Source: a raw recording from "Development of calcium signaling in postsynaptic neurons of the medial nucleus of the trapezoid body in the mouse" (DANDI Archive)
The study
MNTB neurons are glycinergic auditory brainstem relay cells, each driven by a giant glutamatergic synapse, the calyx of Held. The authors image calcium in slices from mice aged one day to three weeks, spanning hearing onset (about day 12), during transmitter receptor agonists or trains of electrical stimuli.

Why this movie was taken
It is one of many recordings made to compare receptor-driven calcium signals across ages; nobody chose it for what it shows. Slice from a male mouse, postnatal day 14; AMPA, an agonist of AMPA-type glutamate receptors, was applied, but time and dose are not stored. Widefield GCaMP fluorescence, brighter when calcium rises. Left: fluorescence, uncorrected for bleaching. Right: smoothed dF/F against each pixel's first 40 s, roughly bleaching-corrected (black -7.7%, dark grey none, white +23%). Paired light and dark edges there suggest movement, slow darkening of cells may be bleaching, and bands or uniform shifts may be optical. 100 frames, about 6 s apart, 0 to 595 s; every second raw frame, pixels binned 4x4, motion uncorrected. Scale unknown; the view may be rotated or mirrored.

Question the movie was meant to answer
Does calcium in MNTB cells change when AMPA is applied at this age, and if so when, in which cells and how?

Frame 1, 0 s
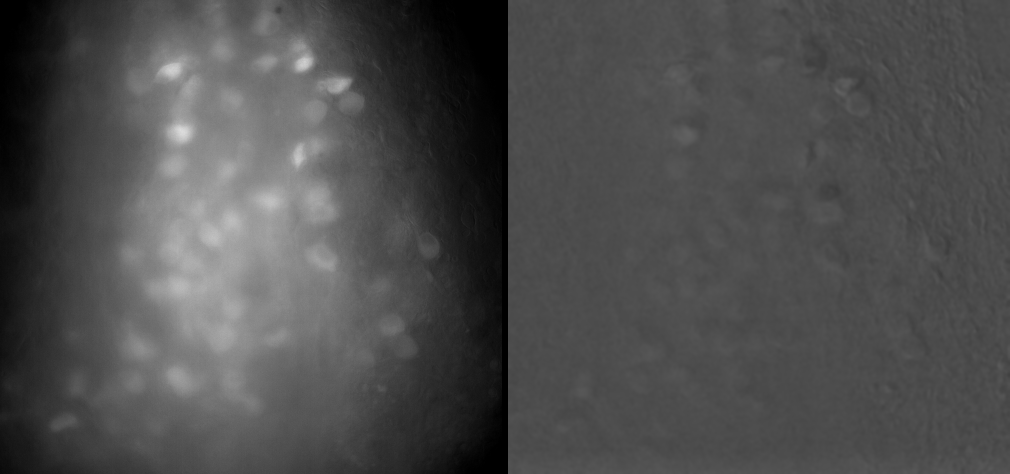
This is a brainstem slice two days after typical hearing onset, with about forty to fifty rounded GCaMP-expressing cell bodies, probably mostly MNTB principal neurons, in a hazy band of out-of-focus tissue. In these cells, the calyx of Held normally releases glutamate onto AMPA receptors around the soma. The resulting fast current fires a precisely timed spike, and the neuron passes inhibition, via glycine, to other auditory nuclei.

Applied AMPA bypasses the calyx and acts on the receptors directly. Calcium could enter through AMPA receptors lacking GluA2, known from other work in these neurons, or through voltage-gated channels opened by depolarisation. Stores might add to it, while pumps, exchangers and binding proteins such as parvalbumin would limit the rise. Potassium currents and receptor desensitisation could also curb it, so the experiment asks how strongly a maturing neuron still responds.

At present the neurons appear to be at rest: dF/F is nearly flat, although this frame belongs to its own baseline. One cell is slightly lighter, while light-dark edges on others suggest small movement. A few somata are much brighter than their neighbours, which could reflect more GCaMP, higher resting calcium, poor health or better focus. Some dimmer cells have a pale rim and darker centre, consistent with sensor kept out of the nucleus.

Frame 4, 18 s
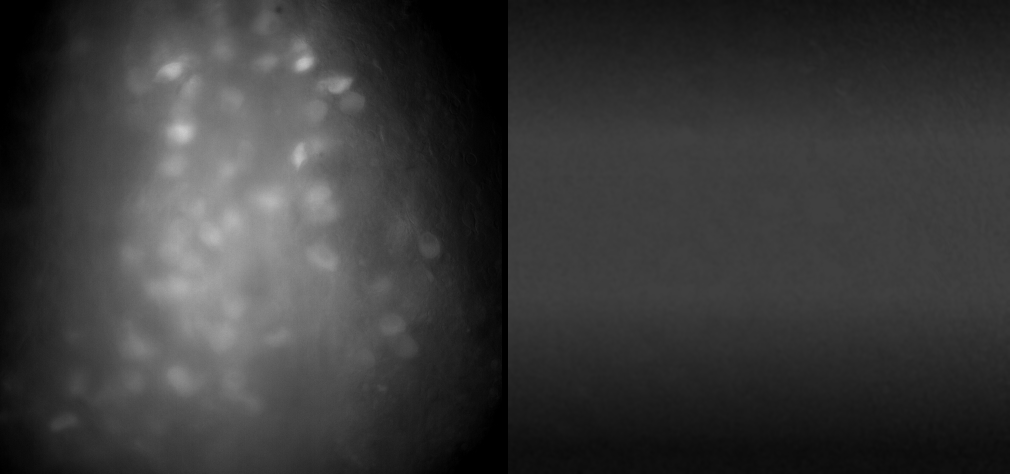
The MNTB neurons remain at rest: over these 18 s no soma brightens relative to its neighbours, so there is no sign yet that AMPA receptors are driving calcium in. The cell bodies keep the same shapes and the same ranking of brightness. The dark bands in dF/F cross cells and cell-free tissue alike, with straight edges that ignore anatomy, so they are probably uneven illumination or readout rather than a fall in calcium; small changes in cells lying beneath them would be hard to judge.

The slightly lighter cell noted at the start fades toward its surroundings by 12 s, as do the light-dark edges on others. That fits slight drift or early bleaching, although a small decline in that cell's resting calcium cannot be excluded. A quiet baseline is plausible here: in other work, mature MNTB neurons in slices fire little without input from the calyx, because low-threshold potassium currents hold them near rest.

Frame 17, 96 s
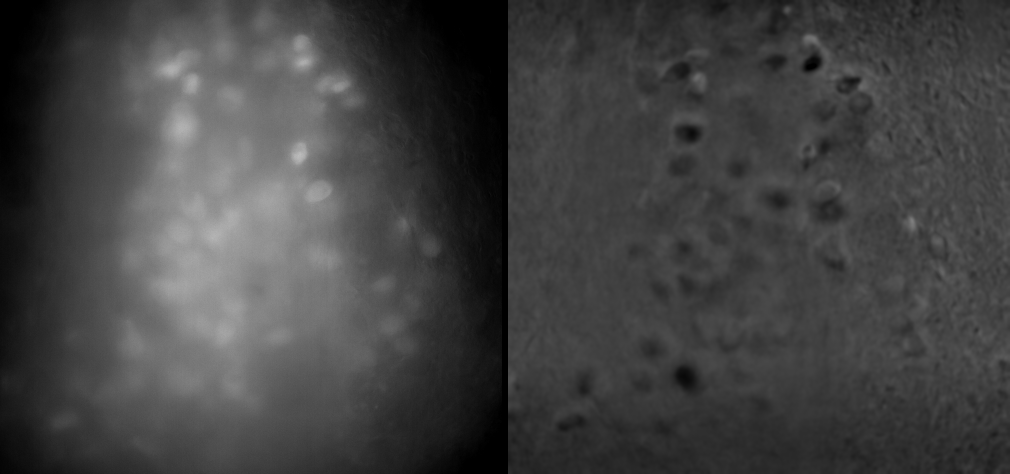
The slice appears to be shifting through the focal plane, and no MNTB neuron yet shows a convincing AMPA-driven calcium rise. From about 42 s many somata fade and blur slowly together, while a few neighbours sharpen into crisp ovals, one with a pale dF/F crescent beside a dark patch. Relief-like texture also grows in the nearly cell-free tissue at the margin, so the movement is not confined to neurons. Drift or a change in bath flow could cause it; swelling from AMPA-driven sodium, chloride and water entry is possible but unproven.

One soma near the lower end of the group behaves differently. It holds its signal until 72 s, then loses about 40% of its contrast by 84 s and 60% by 96 s, while an overlapping cell and the other somata around it barely change. Drift should blur such close neighbours together, so a failing membrane that lets the sensor leak out, or calcium falling from a high level, fits better. A small cell on the sparse side brightens gradually as it sharpens, so it is weak evidence for calcium entry. The dark bands come and go between frames, absent at 42 s and back by 48 s, supporting an optical origin.

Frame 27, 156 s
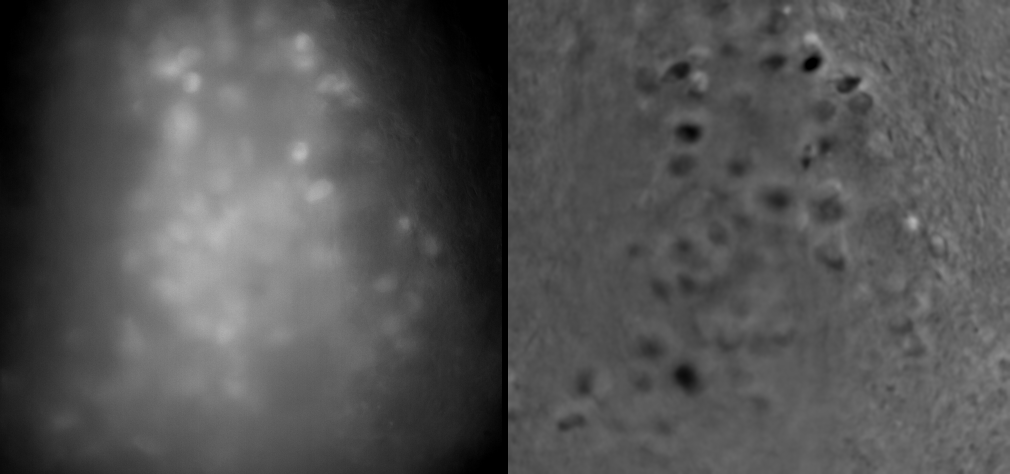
The MNTB neurons still show no shared calcium rise, so either AMPA has not reached them in effective amounts or its effect is too small to separate from the ongoing focus shift. Bath agonist should reach many receptor-bearing somata within a short time of each other, but here the same cells keep their dark dF/F patches, several deepening slowly. The crisp ovals of 96 s soften again by 156 s, which supports continuing movement in depth over a lasting change in cell shape.

The small cell on the sparse side looks like an exception, brightening steadily into a compact, rounded spot in both views. But it narrows as it brightens, so its light is being gathered into a smaller image and its total hardly changes. That is what a resting cell moving into focus should do, and it leaves little room for calcium entry. Its immediate neighbour shows mostly a light-dark rim. The abrupt lightening of dF/F between 108 and 114 s lies mainly along two opposite edges of the field, across cells and cell-free tissue, as the last of the dark bands lifts.

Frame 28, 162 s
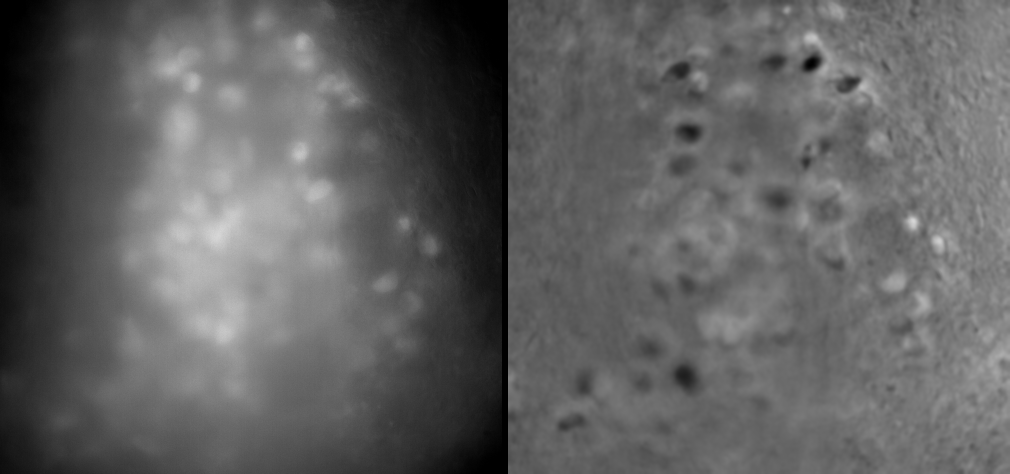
Calcium now appears to be rising in many MNTB cells at once, the first convincing sign that AMPA has reached them. Within one 6 s step, several somata on the sparse side brighten as whole cell bodies, including the small cell's neighbour, until now mostly a light-dark rim, which gains about 60% more light without changing width. A few upper somata and the hazy centre brighten too, the haze probably being light from responding cells and processes below focus. Cell outlines barely move, so a focus shift is a poor explanation.

AMPA receptors are probably depolarising these neurons, with calcium entering through voltage-gated channels, GluA2-lacking receptors or both; the movie cannot separate these.

The response is uneven. Some dark dF/F patches lighten or vanish, probably calcium offsetting earlier signal loss, while the darkest somata and most of the lower group barely change. These may receive AMPA later, respond weakly or be unhealthy; the lower soma that collapsed from 72 s may have too little sensor left to report. The small bright cell begins to gain too, though less than its neighbour, so it may be joining the response.

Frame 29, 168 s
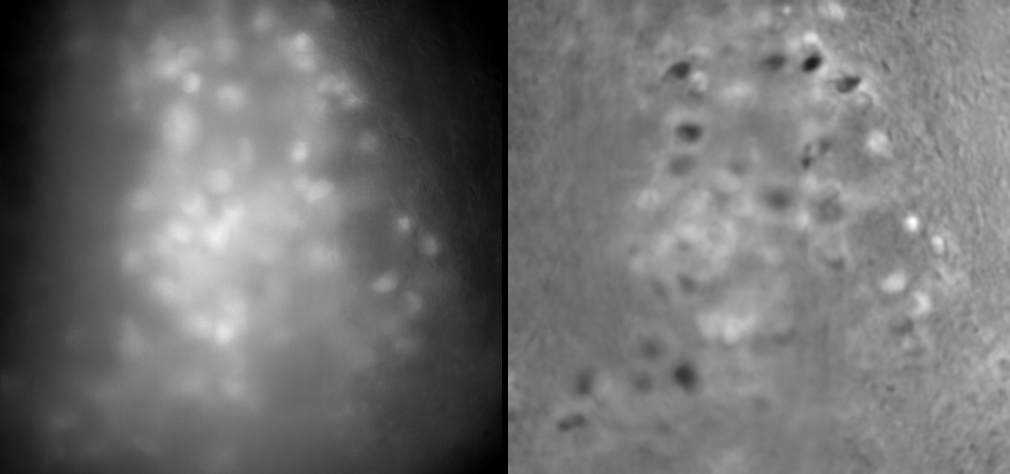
Calcium is still rising and the response is spreading through the MNTB, which supports AMPA arrival over a brief optical change. The neurons of the hazy centre now gain most, emerging in dF/F as several pale, rounded patches, and a soma on its far side from the sparse cells joins them. Near the sparse margin, an upper cell that was only faintly pale at 162 s becomes clearly bright. Lower on that margin, the small cell's neighbour has stopped gaining on its surroundings, so its calcium may be nearing a balance between entry and removal, but two other somata there still rise. The small bright cell rises as well, now without getting narrower, so it is responding to AMPA and not merely coming into focus.

The stagger probably reflects AMPA reaching cells at different depths and positions, though differences in receptors, excitability or buffering could contribute. Blurred light from deeper neurons and processes makes the central spread hard to assign to single cells.

In the lower group, two blurred somata beside the dark patches brighten above their surroundings. The dark upper somata and the darkest lower cell keep their positions and lighten only about as much as the tissue around them. They show no clear response yet, but earlier focus or sensor loss could mask a small one.

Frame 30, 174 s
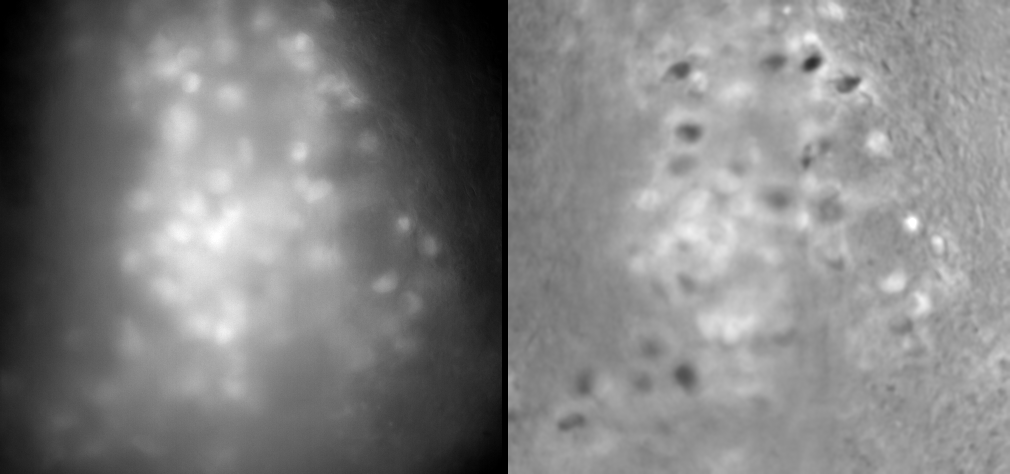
Calcium is still climbing in the central MNTB neurons, now over a third 6 s step. The pale somatic patches there brighten and merge, and the raw fluorescence of the same region rises with them. The gain also extends into the upper group, where a broad, blurred soma and a cell beside one of the dark patches become paler. Outlines stay in place, so calcium entry remains a better explanation than refocusing.

The sparse-margin cells, among the first to respond, hold nearly steady against their surroundings and do not fall back. Entry probably continues there, roughly matched by extrusion and buffering; receptor desensitisation could also be limiting it. The slower central rise fits AMPA still diffusing to deeper cells, whose scattered light would explain why the tissue between somata lightens too.

That spreading haze also lightens the dark upper somata, but they stay as distinct from their surroundings as before, so this is not evidence of their own response. In the lower group the two blurred somata that began to brighten at 168 s hold or extend their gain, while the darkest cell still shows nothing, as expected if it lost sensor before the agonist arrived.

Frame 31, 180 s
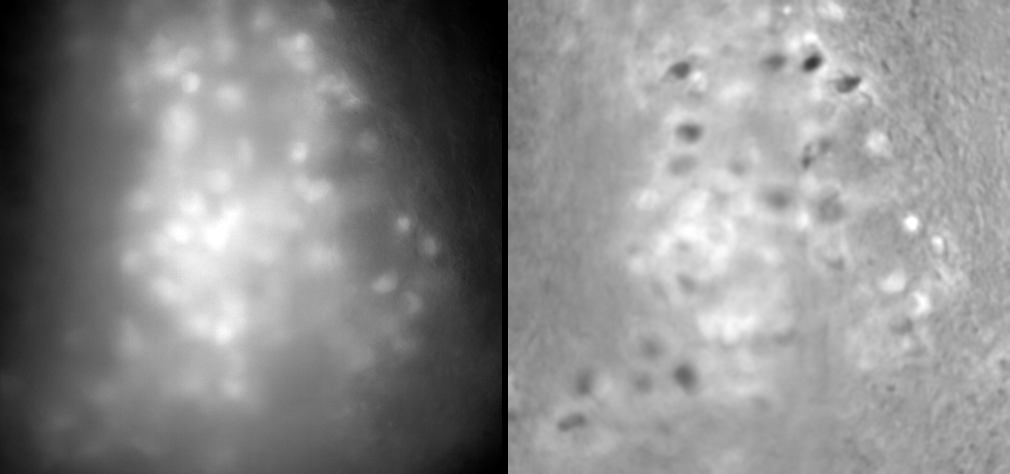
Calcium is still climbing in the central MNTB neurons, a fourth consecutive step, so the AMPA response is sustained rather than a brief transient. The same somatic patches grow paler without moving. One stays ring-like, with a grey middle, which would fit a calcium rise in cytoplasm around a sensor-poor nucleus, though blur makes this uncertain.

The rise also reaches further along the nucleus: faint, broad pale areas strengthen below the central cluster, around the lower group and below the sparse-margin cells. These probably include deeper neurons and processes only now seeing enough AMPA. Some of the gain is shared by tissue between cells, so scattered light or a small optical shift may contribute.

The sparse-margin somata remain on their plateau. The dark somata of the upper and lower groups lighten little more than their surroundings, so they still show no response of their own; their deficit could be lost focus or sensor hiding a modest rise.

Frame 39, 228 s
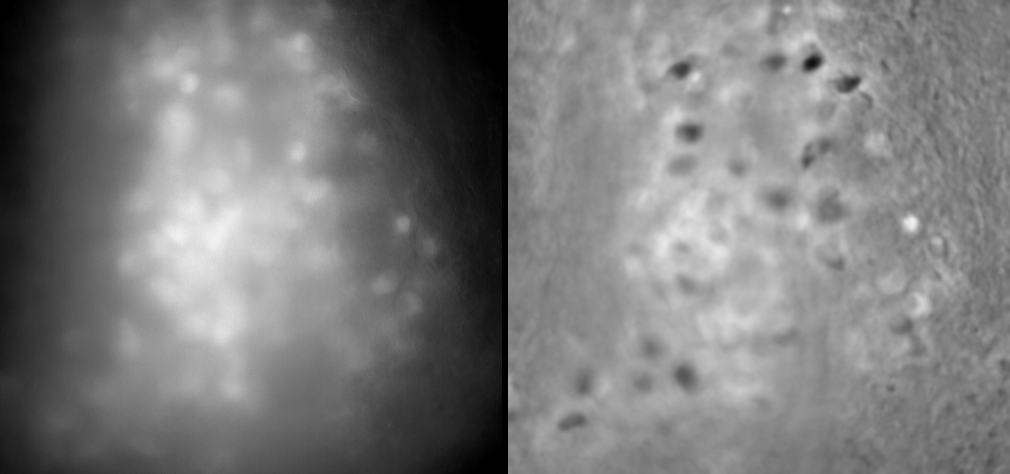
Calcium is now falling in the MNTB neurons, so removal has overtaken entry, and the cells that responded first recover first. By 198 s several sparse-margin somata have lost much of their dF/F gain: the small cell's neighbour is moving back towards a rim around a grey middle and has lost about half of its added light by 216 s without blurring, and the upper margin cell becomes fainter. One lower margin soma stays pale for longer. The central neurons hold near their peak until about 210 s, then fade modestly, keeping roughly 70% of their gain at 228 s.

This first-in, first-out order fits a pulse of AMPA passing through the slice, with pumps, exchangers and mitochondria probably clearing calcium as the agonist washes away. Receptor desensitisation or calcium-channel inactivation could also cut entry. Cell-free tissue darkens too after 210 s, so part of the late fall is probably optical.

The small bright cell rose with the others but has not begun to recover. It may clear calcium slowly or still be taking it in. The dark somata remain dark, still with no response of their own.

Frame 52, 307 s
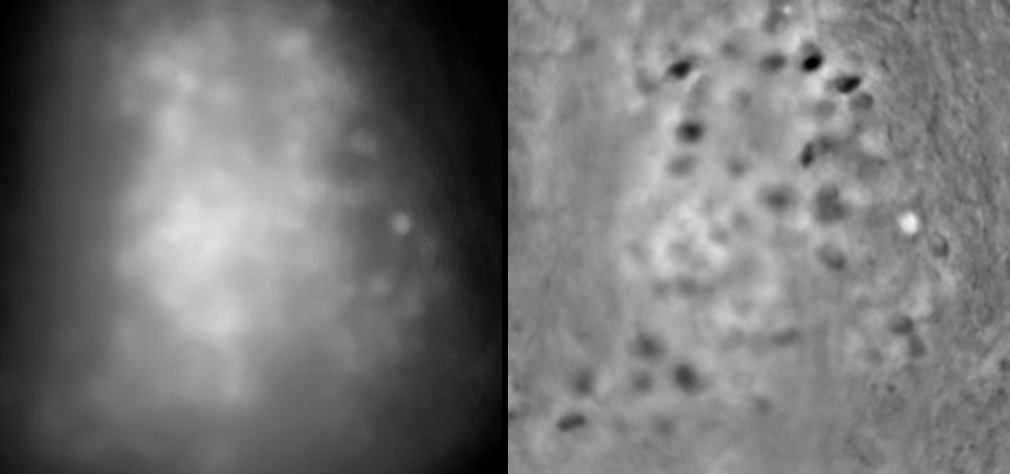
Recovery is now uneven across the MNTB. On the sparse margin, the small bright cell's neighbour is back to its pre-response brightness by about 270 s while still fairly sharp, so at least one neuron has probably cleared its added calcium. A lower margin soma loses peak brightness, but it broadens too and keeps about half of its added light. The central region, including the pale areas below its main cluster, holds roughly two thirds of its peak gain from about 234 to 307 s. Slow clearance, lingering agonist at depth or scattered light could explain that; a lightening between about 264 and 282 s includes cell-free tissue and is probably optical.

No second AMPA response appears. Instead, somata blur together in the raw fluorescence, old dark patches deepen, and new ones appear in the upper group and along the sparse margin, including the small bright cell's neighbour. Movement in depth explains this better than calcium falling below rest, though sensor loss may add to it; swelling cannot be excluded.

The small bright cell brightens again, its peak contrast growing by about a sixth between 234 and 288 s even as it begins to broaden. Coming into focus should narrow it, so slow calcium accumulation in an unusual or stressed cell is plausible, but unproven.

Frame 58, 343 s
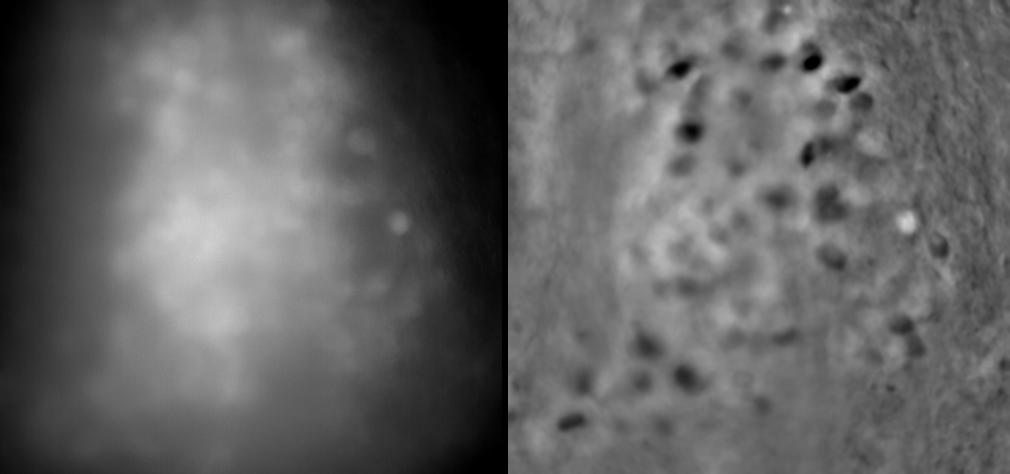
The MNTB neurons show little further recovery that can be separated from focus and illumination. The central somata keep the same pale, patchy remainder above their surroundings. A small sustained calcium elevation, from lingering agonist or slow extrusion, could explain it, but so could altered focus and scattered light left over from the earlier movement. The margin somata go on softening, so their slow loss of contrast is a poor measure of calcium clearance.

The whole field darkens, mostly after 325 s, but cell-free tissue darkens by a similar fraction to the neurons, and the tissue shifts slightly sideways at the same time. This is probably optical, perhaps from a change in the bath or stage, and not a shared fall in calcium. The dark somata deepen along with it and show no separate loss.

The small bright cell moves with the tissue and dims more than its surroundings, its peak contrast falling by about a tenth. Because it also broadens, most of its light is spread out and not lost, so defocus explains the dimming and its proposed calcium accumulation shows no clear reversal. No soma begins a new response.

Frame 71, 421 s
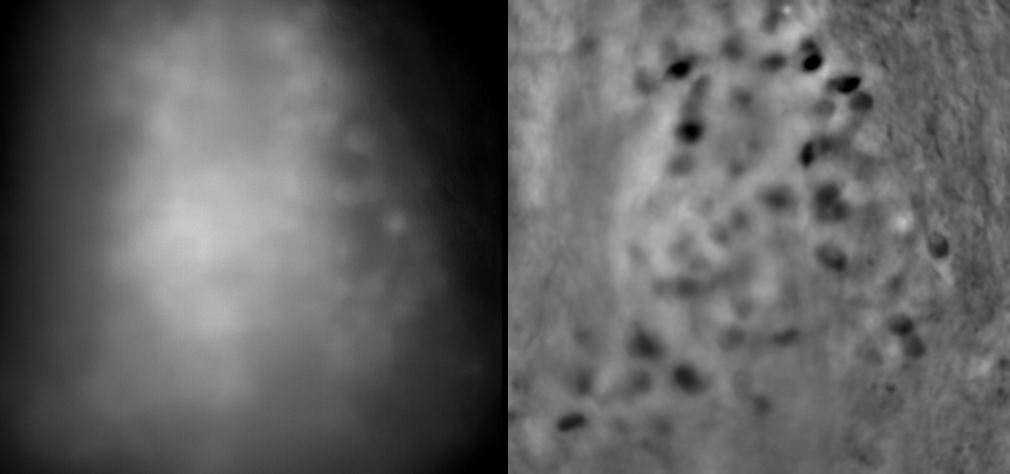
The MNTB neurons show no new AMPA response, and most stay close to where recovery left them. The central somata keep a weak pale remainder, but it becomes slightly softer while grey patches within it grow more distinct. Residual calcium may still be clearing there. However, a pale strip without clear somata strengthens along the nucleus's far edge, so slow tissue movement is probably reshaping the signal too.

The clearest change is in the small bright cell, which fades steadily from 343 s and ends as a broader, less distinct spot in both views. Its peak falls by about a third while its image spreads, so its total light drops far less than its brightness suggests. It also shifts slightly, and its neighbour changes from a rimmed profile to a more uniformly dark oval, so both cells are probably leaving focus. The fade is therefore weak evidence for calcium extrusion, and it neither confirms nor removes the slow accumulation suggested at 307 s.

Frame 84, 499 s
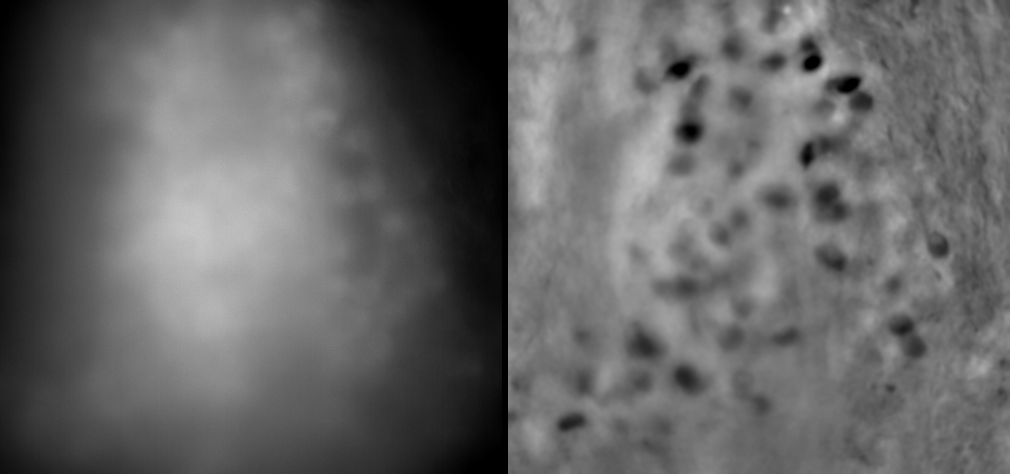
The small bright cell on the sparse side goes on leaving focus, while the MNTB neurons around it change little relative to one another. It fades gradually from 421 s and by 499 s is barely paler than the surrounding tissue in dF/F, and only a faint, wide spot in raw fluorescence. The spot broadens as it dims, so most of its light is being spread out, and neither falling calcium nor loss of sensor is needed. Its dark oval neighbour keeps a crisp outline in dF/F, but that outline comes from the sharp baseline image; in raw fluorescence the neighbour has almost disappeared, and nearly all other somata have dissolved into haze. A modest calcium fall could be hidden beneath this blur.

The central region keeps its weak, patchy remainder without clear further decline, so this may be left-over focus change as much as slow calcium clearance. The lower tissue darkens around 475 s and recovers by 499 s, across cells and cell-free areas alike, which is probably optical. No neuron begins a new AMPA response.

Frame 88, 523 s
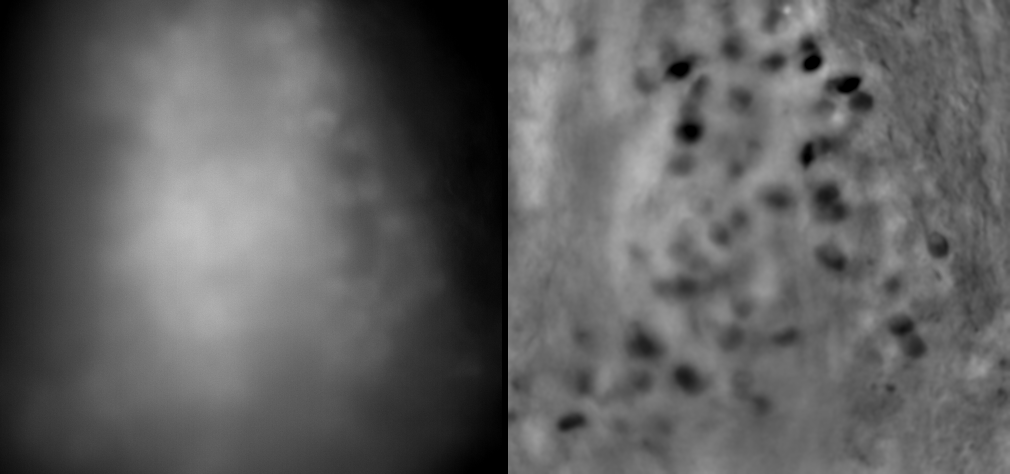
The MNTB shows no new calcium change: over these 24 s no soma gains calcium relative to its neighbours, and no second AMPA response begins. The central region keeps the same weak, patchy remainder. With little measurable decline here, a fixed focus offset or scattered light explains it at least as well as slow calcium clearance, although a small sustained elevation remains possible.

The dark somata keep their shapes in dF/F, but those shapes are inherited from the baseline image and do not show that drift or swelling has stopped; raw fluorescence holds hardly any distinct somata. The dark cells include some that responded earlier, such as the small bright cell's neighbour. Their darkness is therefore a poor guide to which neurons can respond to AMPA, and probably does not mean calcium below rest.

The small bright cell is barely distinguishable from the surrounding tissue and still broadening as it dims, so it is still leaving focus. The slight general darkening includes cell-free tissue and is probably optical or residual bleaching.

